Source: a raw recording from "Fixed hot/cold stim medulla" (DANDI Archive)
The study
The authors image live larval zebrafish by two-photon microscopy while the water flowing past them is warmed and cooled, and ask how neurons of the medulla represent hot and cold. Hindbrain planes were recorded one after another, each during its own run of the same temperature sequence.

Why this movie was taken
It is one plane (index 10) of the series from fish 94, 5 days old, nac -/-, Elavl3-H2B:GCaMP6s; it was not chosen for what it shows. The calcium indicator sits in neuronal nuclei: each small spot is a nucleus, brighter when its neuron is active. One grey panel, aimed at the medulla but possibly including neighbouring regions; orientation is not given. 171 frames, each a 6.3 s average of 15 raw frames, cover 0-1068 s; 0.893 µm per pixel. Water starts near 24.8 °C. Main changes: cooling to 19.3 (31-82 s), back to 24.8 (by 108 s), stepwise warming to 33.1 (139-228 s), cooling to 19.4 (325-417 s), warming to 24.5 (501-545 s) and 31.3 (629-663 s), cooling to 25.7 (739-810 s) and 19.0 (875-927 s), warming to about 28 (973-1010 s), then a dip and rise. Averaging hides fast events; speckle is photon noise; focus may drift; motion and bleaching are uncorrected.

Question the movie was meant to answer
Does nuclear fluorescence in this plane change with water temperature, and if so where and when?

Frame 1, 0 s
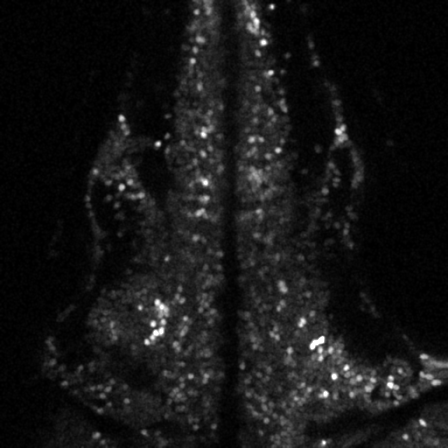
The hindbrain of a 5-day-old zebrafish lies here as two mirror-image halves of packed neurons, separated by a dark, nucleus-free midline. The narrow end probably leads toward the spinal cord, and the wide end toward the anterior hindbrain. Outside the brain, looped strands of labelled nuclei on both sides may be cranial ganglia or tissue around the ear, though this plane alone cannot settle it.

In other work on larval zebrafish, sensory neurons of the trigeminal ganglion carry heat signals into the hindbrain, where circuits transform them and drive swimming and turning. When a neuron fires, calcium enters, reaches the nucleus and brightens H2B-GCaMP6s, which fades over seconds. The coming cooling and warming will test whether neurons follow absolute temperature, its direction of change, or neither.

At about 24.8 °C, before the first cooling, most neurons are dim and a minority bright. The most striking are a compact cluster lateral in one half of the wide region and a smaller, very bright group in the other, with more bright nuclei along the narrow end. They may be active at rest, or simply express more indicator. One frame cannot separate these, so this pattern is only a baseline, not a temperature response.

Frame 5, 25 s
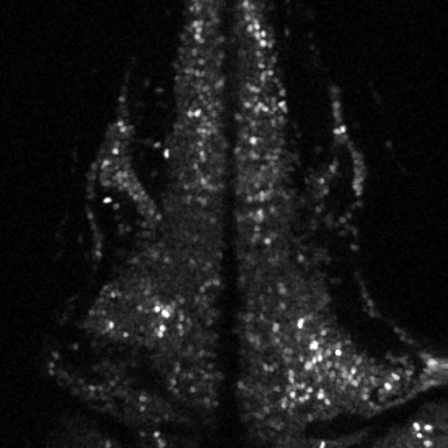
The neurons have had no temperature change yet: water is still near 24.8 °C and cooling begins at about 31 s, so nothing here is a response to cold or heat. Many bright nuclei are nonetheless different ones. In the lateral cluster of one half several fade from view while others persist, and across the wide region nuclei near the midline give way to a dimmer, more even field, as more bright nuclei appear laterally in the other half.

Spontaneous firing could brighten or dim individual neurons, but it cannot reshape tissue. The strands outside the brain change form too, and one now shows a dense band of packed nuclei, which fits a cranial ganglion better than before. The fish has therefore probably shifted through the focal plane, mostly in the first 13 s, bringing different cells into view. Correcting the first note, 0 s is a poor baseline; the steadier 19–25 s view is safer.

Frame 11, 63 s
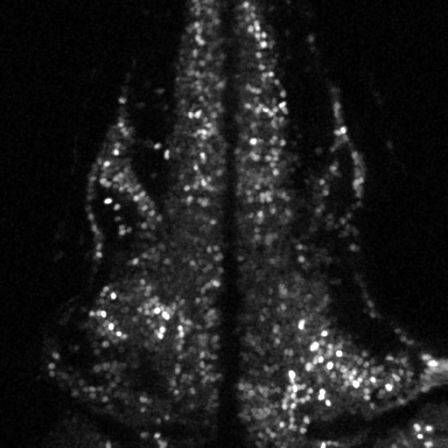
As the water cools, probably to about 21-22 °C by now, neurons brighten over much of this plane, mostly gradually from 44 s onward. In the half that was dimmer near the wide end, the lateral cluster gains bright members and faint nuclei beside the midline become distinct. More nuclei also stand out along the narrow end. This timing fits cold-driven activity, or a wider change in arousal.

A row of neurons near the wide end of the other half behaves differently: it brightens in one step at 31 s, just as cooling begins, and persists. At that moment the opposite cluster briefly dims, so a small tilt or shift of the fish is more likely than a response to cold.

Nuclei in and around the probable ganglion also become brighter and sharper. Such a shared change could include focus drift or a direct temperature effect on the indicator, so cold-responsive cells cannot yet be assigned. Fading as the water rewarms would strengthen the link to temperature, but not by itself prove neural firing.

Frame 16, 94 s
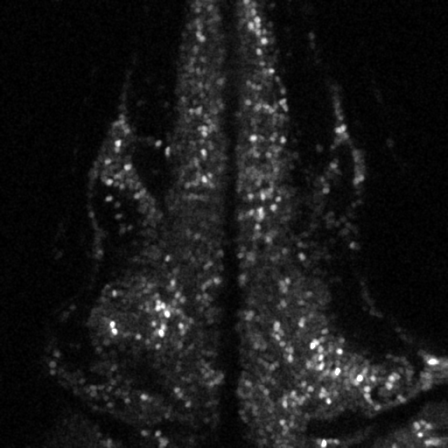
Dimming now spreads through many neurons as the water turns from its coldest point (about 19.3 °C at 82 s) back to probably 22 °C. The lateral clusters in both halves stay bright through 75–82 s, then weaken at 88 and 94 s, the order expected if cold-driven calcium were falling. But nuclei of the probable ganglion and the thin strands outside the brain fade too, so tissue movement or a direct temperature effect on the indicator remains possible.

Movement is clearly part of it. The row near the wide end that appeared at 31 s breaks up from 75 to 82 s, before rewarming, while a different chain of nuclei appears closer to the midline, and by 94 s a ring of nuclei replaces the far lateral part of the cluster. This supports the earlier reading of that row as a shift or tilt.

Nuclei midway along that half stay visible or sharpen while others fade, so the loss is not uniform. Repeated cooling is needed to identify cold-responsive neurons.

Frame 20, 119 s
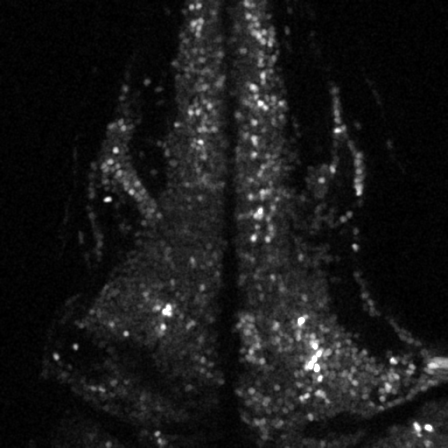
Dimming continues through the end of rewarming: from 94 to 107 s neurons in both halves fade, including both lateral clusters and many bright nuclei along the narrow end. Falling calcium after the cold would fit this, but nuclei of the probable ganglion also fade, so warming of the indicator itself or slow defocus could contribute.

Between 107 and 113 s, as the water settles near 24.8 °C, the fish probably shifts abruptly. The probable ganglion changes from a broad patch with a lateral ring to a narrow band of packed nuclei, and a rounded cell clump appears beside the opposite strand. Firing cannot reshape tissue this way. One half gains an oblique row of very bright neurons and a group beside the midline, while the other loses many resolved nuclei, which suggests a tilt. This view holds at 119 s, so the recovered brightness is not evidence of a response to rewarming, and these cells need a fresh baseline before the coming heat.

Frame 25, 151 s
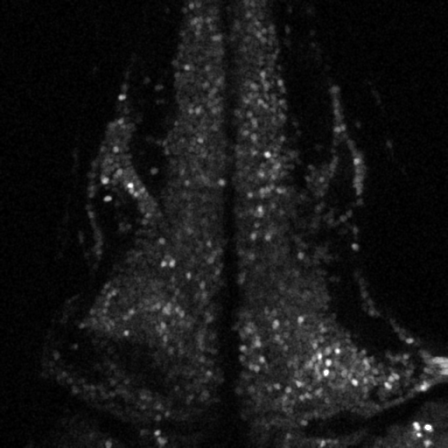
Early warming, from 139 s, brings no clear heat-evoked brightening. Instead, many neurons dim, gradually at first and then sharply between 144 and 151 s. The oblique row of bright neurons is already weakening by 132–138 s, before the heat, and is largely lost by 151 s, as many bright nuclei along the narrow end fade too.

Tissue movement probably explains much of the late step. In the opposite half, a tight bright group disappears as a pair of nuclei appears toward the narrow end. That pair, a nucleus beside the midline and one on the strand outside the brain all show at 138 s, recede at 144 s and return at 151 s, as if the fish briefly moved to this plane and back before staying there. Suppressed firing or warming of the indicator could add to the dimming.

One neuron beside the row brightens at 132 s, peaks at 138 s and weakens at 144 s while most neighbours stay recognisable. This is a plausible calcium transient, but it begins before warming.

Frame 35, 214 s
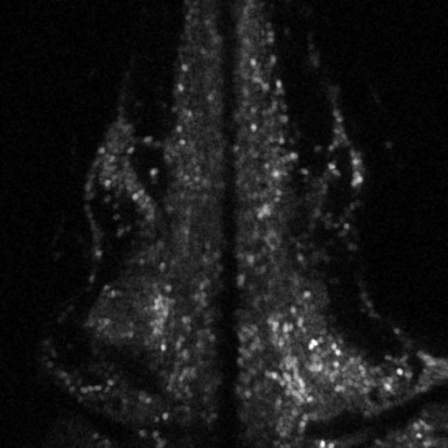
As the water warms stepwise toward 33 °C, some neurons brighten early and then fade, but the fish also keeps changing plane. By 163 s many neurons of the lateral cluster in the brighter half, and several in the opposite probable ganglion, are brighter, arriving with two abrupt changes of view; they stay so at 170 s and most have weakened by 182 s. That fading begins as the water cools briefly between warming steps (176-198 s, from about 30 to 28.6 °C), so it could follow the small fall in temperature as well as adaptation to warmth. Tissue movement contributes, because a column of nuclei between cluster and midline becomes prominent at 182 s. At 214 s the strand joining ganglion to brain and a bright pair in the cluster, both seen at 163 s, show again, but dimmer, although much of the surrounding view differs.

One neuron between cluster and midline is a better calcium candidate: it brightens by 182 s, remains bright at 195 s, then dims at 201 s while its bright medial neighbour persists. Nothing yet ties it to heat rather than spontaneous firing. Activity sustained with absolute temperature is not evident across the plane.

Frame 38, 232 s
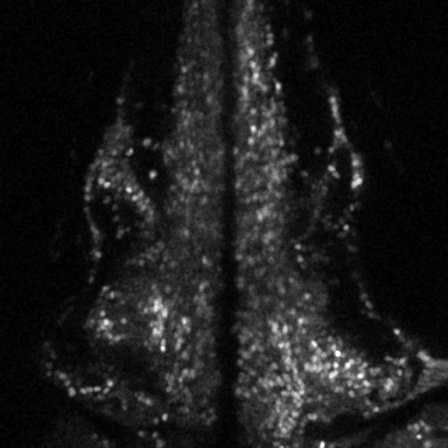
As the water reaches its hottest point, about 33 °C at 228 s, many neurons of the lateral cluster in the brighter half become brighter by 220 s and stay so through 232 s. In the other half, the lateral patch and its neighbouring column brighten mainly at 226-232 s. Recruitment by heat would fit, as would a broader rise in arousal. This slightly weakens the last note's doubt about sustained activity in the heat, but a few frames cannot separate temperature from its rate of change.

The fish still moves. Rows of nuclei along both edges of the narrow end stand out at 220 s and are mostly gone at 226 s, when nuclei look smeared; by 232 s a different, denser set fills one side. Such quick, mirrored loss is more like a plane change than calcium decay.

One neuron medial to the cluster brightens at 220 s, stays bright at 226 s and dims at 232 s, a possible calcium transient, though movement could produce it.

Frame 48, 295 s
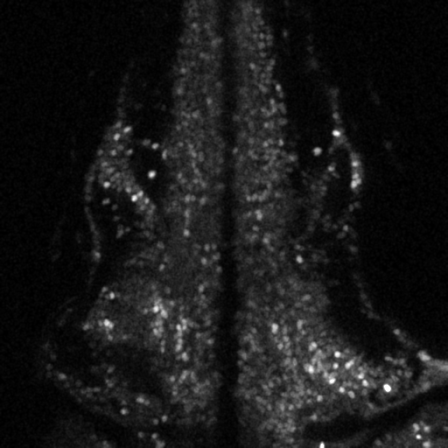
The water drifts only from about 33 to 32 °C after 228 s, and neurons of the plane do not respond as one. Many in the lateral cluster of the brighter half remain bright through 295 s, while nuclei along the same side of the narrow end fade from 245 s. That contrast would fit sustained activity in some neurons and adaptation in others, but the fish keeps moving.

At 264 s nuclei are smeared lengthwise and the column medial to the cluster is lost; it returns by 276 s, so the fish probably moved and came back. Between 283 and 295 s the column largely disappears again as nuclei sharpen in the opposite half and two outside the brain brighten, probably another tilt rather than calcium decay.

One neuron in the far lateral cluster is bright by 239 s and stays bright despite the 264 s movement. A nucleus in the same place was already bright at 170-207 s and looked dimmer only while the plane was shifting at 214-232 s. It is therefore probably a persistently bright cell that came back into view, rather than one recruited by prolonged heat; the coming cooling will test this.

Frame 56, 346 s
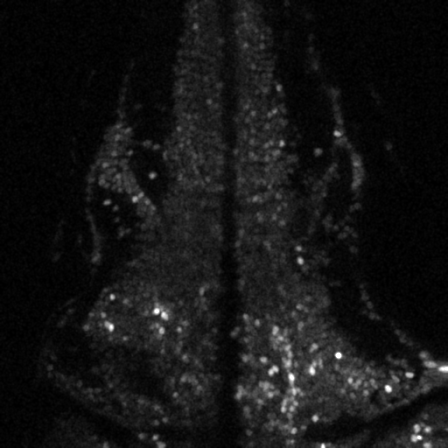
Neurons of the lateral cluster in the brighter half lose much of their brightness while an oblique row medial to them brightens, but both changes begin before cooling. The cluster is dimmer by 314 s, in nearly steady heat, and thins further to 346 s; the row emerges from about 314 s and strengthens through 346 s, when the water is probably near 28-29 °C. Adaptation to prolonged heat could explain the fading, and cooling might add to the later brightening, but it cannot have started either.

A slow tilt is at least as likely: columns of nuclei in the opposite half fade, and the bright row with a group beside the midline resembles the view at 113-119 s. The probable ganglion dims but keeps its outline, so no large jump occurred.

The far lateral candidate neuron, and another in the cluster, stay bright through 346 s while neighbours fade. Early cooling has therefore not silenced them, though nuclear calcium decays slowly and the water is still warm.

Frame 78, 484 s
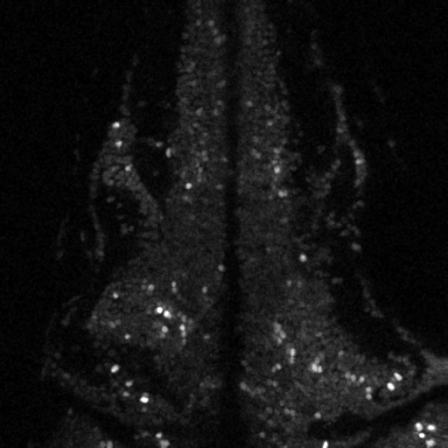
Cooling is accompanied by the clearest temperature-timed response so far. In the half beside the probable ganglion, neurons of the lateral cluster change little while the water falls from 31 to about 25 °C (to 371 s), then brighten from about 377 s, many more by 390 s, and most strongly at 415 s, about 65% above 371 s, as the water reaches about 19.7 °C. They then dim by 440 s and are back near their earlier level by 484 s, although the cold is held. Nuclei along both sides of the narrow end rise too, but only 10-20%. This fits neurons driven by cooling into a cold range, or the arrival of cold, then adapting. Because temperature is nearly steady during the fading, a direct thermal effect on the indicator cannot explain it.

The ganglion keeps its outline and rises and falls about half as much, arguing against a large jump, but the opposite oblique row shortens and its midline group fades, so slow tilt may contribute.

A pair within the responding cluster stays bright throughout. The far lateral candidate in the opposite half dims at 364-390 s but is bright again in the cold, weakening the idea that it encodes heat. Two neurons below the cluster brighten by 440 s and persist, possibly with sustained cold.

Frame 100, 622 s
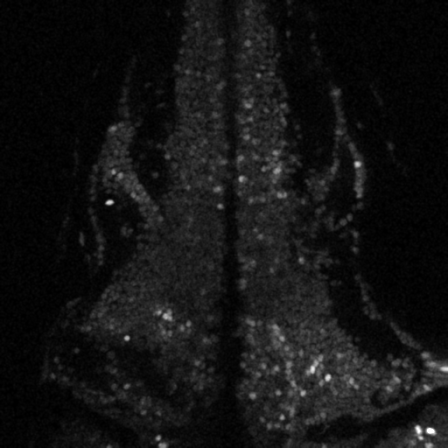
Many neurons lose their cold-period brightness as the water warms to about 24.5 °C (501-545 s), but only the early part of this fading can reasonably be linked to temperature. The two neurons below the lateral cluster, suggested last time as following sustained cold, are still bright at 509 s and weak by 528 s, while the probable ganglion keeps its outline and three bright nuclei. This supports that idea, although the cluster dims too and new nuclei already appear in the opposite half, so some movement has probably begun.

By 553 s the fish has probably tilted. The ganglion narrows, a bright nucleus appears beside it, and the far lateral candidate disappears, so its loss is no evidence of silencing.

In the half opposite the ganglion, nuclei beside the midline and along the narrow end become prominent by 578-597 s, in steady water. Delayed activity is possible, but settling into the new plane could explain it. The 597-622 s view is a fairly stable baseline for the warming due at 629 s.

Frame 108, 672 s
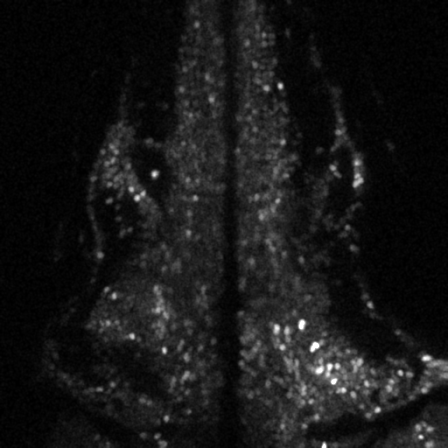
Neurons of the lateral cluster in the half opposite the probable ganglion probably respond to heat, as many brighten while the water warms toward 31.3 °C (629-663 s). They match their 622 s state at 628 s, before warming. A few very bright members show by 641 s, but the fish also moves: a bright nucleus beside the ganglion vanishes and the opposite half's tight group fades. More movement by 653 s brings a bright nucleus into view between ganglion and brain.

The later rise is better evidence. From 653 to 666 s that nucleus and a bright pair in the ganglion hold their places, yet many cluster neurons brighten and stay so at 672 s. One neuron at the cluster's medial edge goes from dim to among the brightest, while its medial neighbour weakens. Defocus explains such opposite changes poorly, and direct warming of the indicator would more likely dim it. With the similar brightening at 220-232 s, this strengthens the case for heat-driven recruitment, although a small tilt or heat-evoked arousal remains possible.

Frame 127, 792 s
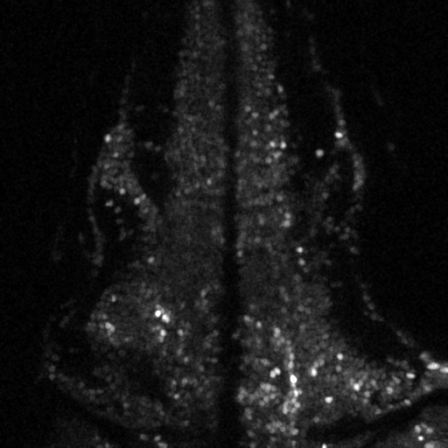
Neurons of the heat-brightened lateral cluster mostly stay active through the held heat and weaken once the water cools. With the water steady near 31.5 °C, the cluster's average signal at 722-735 s equals that at 672-685 s; it then falls by about a fifth by 754 s, with cooling under way from 739 s and the water near 30 °C. This fits activity that lasts as long as the warmth, or that cooling switches off. The very brightest members do dim earlier, by 722-735 s, so some neurons may adapt. The brighter 691-716 s views include movement, since at 710 s the nucleus between ganglion and brain nearly vanishes and then returns. That nucleus is present at 672, 729 and 754 s, making these views more comparable, although it and the ganglion are dimmer by 754 s, so slight defocus may contribute.

The cluster beside the ganglion hardly changes while the water falls from 31.5 to about 27 °C, so falling temperature in this warm range does not recruit it as the earlier cooling to 19 °C did.

From 773 s the nucleus between ganglion and brain fades as another appears inside the opposite strand, so the fish has probably tilted again. The oblique row strengthens, and by 792 s the group beside the midline stands out, resembling the 113-119 and 346 s views. Two neurons at the lateral brain margin brighten gradually from 754 to 792 s despite the tilt, a tentative candidate for the colder step ahead.

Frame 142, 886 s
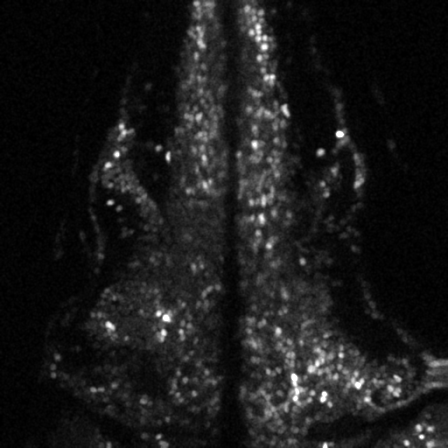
Neurons along both sides of the narrow end stand out strongly by 886 s, about 11 s into the new cooling, when the water is probably near 23 °C, but most of this step is a return to a plane already shown at 861 s, before cooling. Against that view the narrow end is about 30% brighter and the lateral cluster opposite the ganglion about 20%, while the probable ganglion gains about 15%. The excess could be an early response to falling temperature, or to the motor activity and arousal that cooling can evoke.

The fish has been changing plane for some time: between 804 and 823 s the lateral nuclei of the narrow end give way to more medial ones, partly return by 854 s, and brief excursions follow at 861 and 886 s. Those at 823 and 861 s fall in nearly steady water, so cooling cannot have caused them. The nucleus inside the opposite strand is dimmer at 886 than at 823 s although narrow-end neurons are brighter, so general brightening or refocus alone explains the change poorly.

The two margin candidates no longer stand out as a bright pair, so they remain untested. The cluster beside the ganglion, which responded to the earlier cooling, has barely changed yet, and its persistent bright group still seems temperature-independent.

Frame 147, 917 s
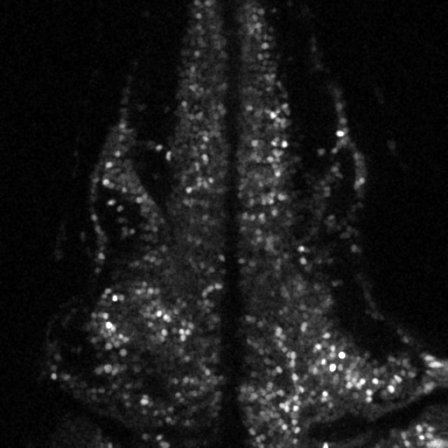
Neurons of the lateral cluster beside the probable ganglion are again recruited by cooling, and neurons elsewhere brighten with them. The cluster changes little through 898 s, brightens at 905 s and includes many more bright nuclei by 911-917 s, when the water is probably near 20-21 °C. The fish flickers between two planes, but like-for-like views agree: the cluster is about 25% brighter at 905 than at 886 s, and 30% brighter at 917 than at 898 s, while the ganglion gains about 13% each time. This repeats the 371-415 s response, so cold-driven activity is now the better explanation than movement or a direct thermal effect on the indicator. Whether the neurons follow falling temperature or cold itself stays open.

The strong narrow-end brightening comes and goes with the plane: it recedes at 892-898 s, returns at 905 s and recedes again by 917 s. Within each plane it still grows, and against a similar view before cooling (873 s) the narrow end and the opposite lateral cluster are about 45-55% brighter at 917 s, close to the ganglion-side cluster's 60% and well above the ganglion's 27%. This cooling therefore probably recruits neurons in both halves.

In the opposite half, a medial group of bright neurons dims by 905 s even in the matched view, possibly through reduced firing.

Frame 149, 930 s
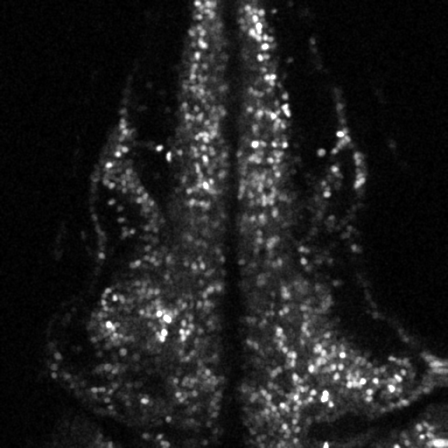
Cooling ends at about 19 °C (927 s), and the cluster beside the ganglion is still gaining calcium signal. From 917 to 924 s the tissue holds nearly still and the cluster rises only slightly, though a medial group that includes two very bright neurons strengthens. At 930 s the fish has returned to the other plane, so the fair comparison is 905 s: the ganglion-side cluster is about 30% brighter than it was then, the opposite cluster and narrow end about 10-15%, and the ganglion only 4%. Recruitment therefore continues to the end of the cooling and is strongest in this cluster.

In the narrow end opposite the ganglion, one neuron brightens at each step to 930 s while a lateral neighbour stays bright or dims slightly. This is a reasonable calcium candidate, tied to late cooling or cold only by timing.

The sudden step at 930 s, with nuclei brightening along both sides of the narrow end, the nucleus inside the opposite strand reappearing and different ganglion cells showing, repeats the 886 and 905 s view. The step itself, and the dimming of the cluster's far lateral members, are therefore mostly the plane.

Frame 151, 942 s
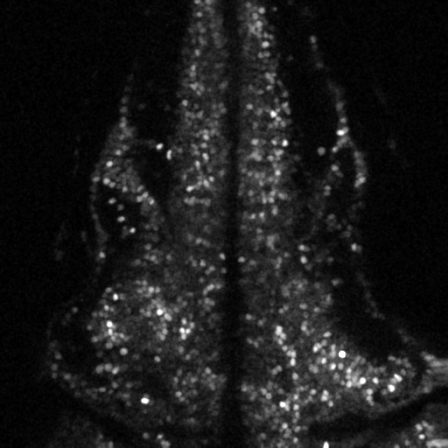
Neurons of the cluster beside the ganglion hold most of their signal in the first seconds of held cold (about 19 °C since 927 s), and the apparent loss at 942 s is mainly the fish changing plane again. Brightness peaks at 936 s, then drops in one step in the cluster (about 18%), narrow end (35%) and ganglion (20%), while the pattern of narrow-end nuclei returns to its 917 s form. Against 917-924 s the cluster is no dimmer, so adaptation is not yet evident. A few cells may already be losing calcium: the medial pair that strengthened by 924 s weakens at 936 s and is much dimmer by 942 s, while a bright neighbour and far lateral members persist.

The narrow-end candidate is bright at 936 s and ordinary by 942 s, but the plane change could produce that too.

The two neurons below the cluster that stayed bright through the earlier long cold brighten again. They had strengthened by 917 s and are brighter still at 942 s, although the plane has flickered, which supports the idea that they follow cold itself.

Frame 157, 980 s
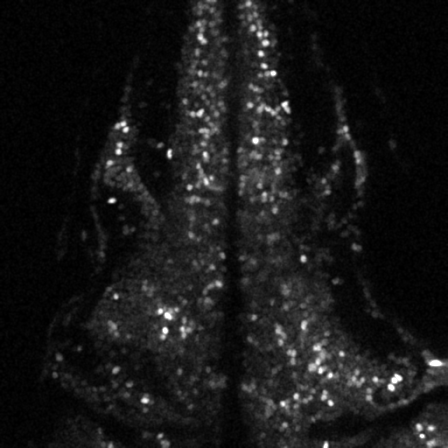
Neurons in the lateral cluster beside the probable ganglion now lose calcium signal in held cold: many far lateral members weaken from 949 to 967 s, before warming begins at 973 s, and the cluster's average falls about 22% from 942 to 967 s while the ganglion falls 8%. This supports the earlier view that the response to cooling adapts. The two neurons below the cluster behave differently, staying bright through 967 s and dimming by 980 s as warming starts, as they did after the long cold. A few neurons at the cluster's medial edge also persist or brighten by 961-967 s and stay bright to 980 s, so they might follow sustained cold too, though spontaneous firing or slight tilt is possible.

In the opposite half, a compact group just medial to the lateral cluster brightens at 974 s and further at 980 s, while a very bright lateral neighbour dims. Warming can hardly have started this, because the water has gained less than 1 °C, to about 19.4 °C at 980 s. Nuclei along both sides of the narrow end brighten at the same time, and different ganglion nuclei already stand out at 967 s, so a slight shift of the fish is the likelier cause; whether the group stays bright as warming continues will help test it.

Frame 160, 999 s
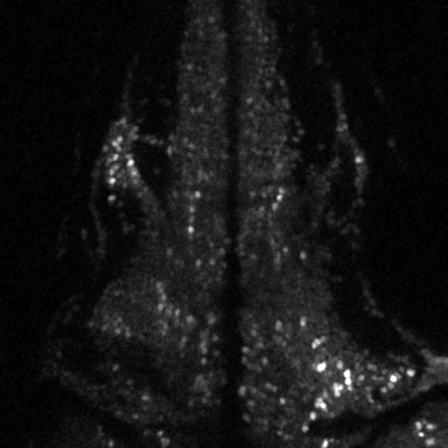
The cluster opposite the ganglion may be recruited by rewarming, with water probably near 22-23 °C by 993 s. Its compact medial group strengthens at 986 s, and one member is very bright by 993 s as more lateral neurons brighten. Meanwhile, the bright group medial in the ganglion-side cluster dims by 993 s, as cold-sustained activity would, and the two cold-sustained neurons below that cluster fade steadily from 980 to 999 s. But narrow-end and ganglion nuclei dim together, and nuclei emerge beside the midline opposite the ganglion, so slow tilt also fits.

By 999 s the fish has probably jumped to another plane: narrow-end nuclei vanish on both sides, the ganglion shows dense bright cells and a chain joining it to the brain, and the oblique row reappears. Its brightness is therefore not a clear warming response.

One neuron near the base of the narrow end, opposite the ganglion, goes from faint at 986 s to bright at 993 s and persists through the jump. It is a better calcium candidate, linked to warming only by timing.

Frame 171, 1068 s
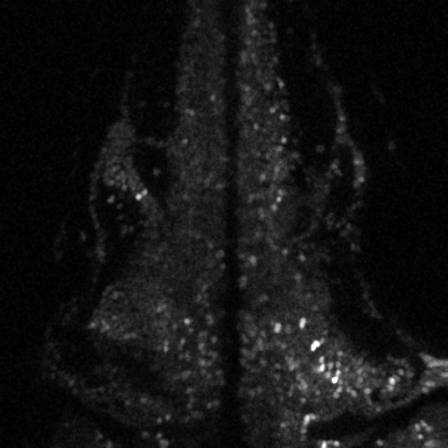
Several neurons in the lateral cluster opposite the probable ganglion stay bright around the end of warming, and weaken and recover with the final dip and rise, although movement prevents a firm link. Members of a bright chain already show at 1005 s as the water warms, look dimmer at 1011 s when the view jumps, and stand out again at 1024-1030 s, in steady 28 °C water. Just medial to the chain, one neuron dims by 1024 s as its lateral neighbour brightens, which suggests calcium more than focus, though a slight tilt remains possible. Warmth, arousal or spontaneous firing could sustain them.

By 1043-1055 s, as the water falls to about 25.5 °C, the chain weakens while nuclei near the midline and in the ganglion-side cluster stand out; it strengthens by 1068 s as the water returns to 28 °C. The timing fits warm-driven activity, but a bright pair at the ganglion's edge fades and returns too, and the view jumps at 1068 s, so movement explains at least part of this.

Over the recording, the best evidence is recruitment of the ganglion-side cluster by all three coolings to about 19 °C, with fading in held cold, and two neurons below it that stay bright in held cold. The opposite cluster brightens in heat, less certainly, and also during two of the coolings.

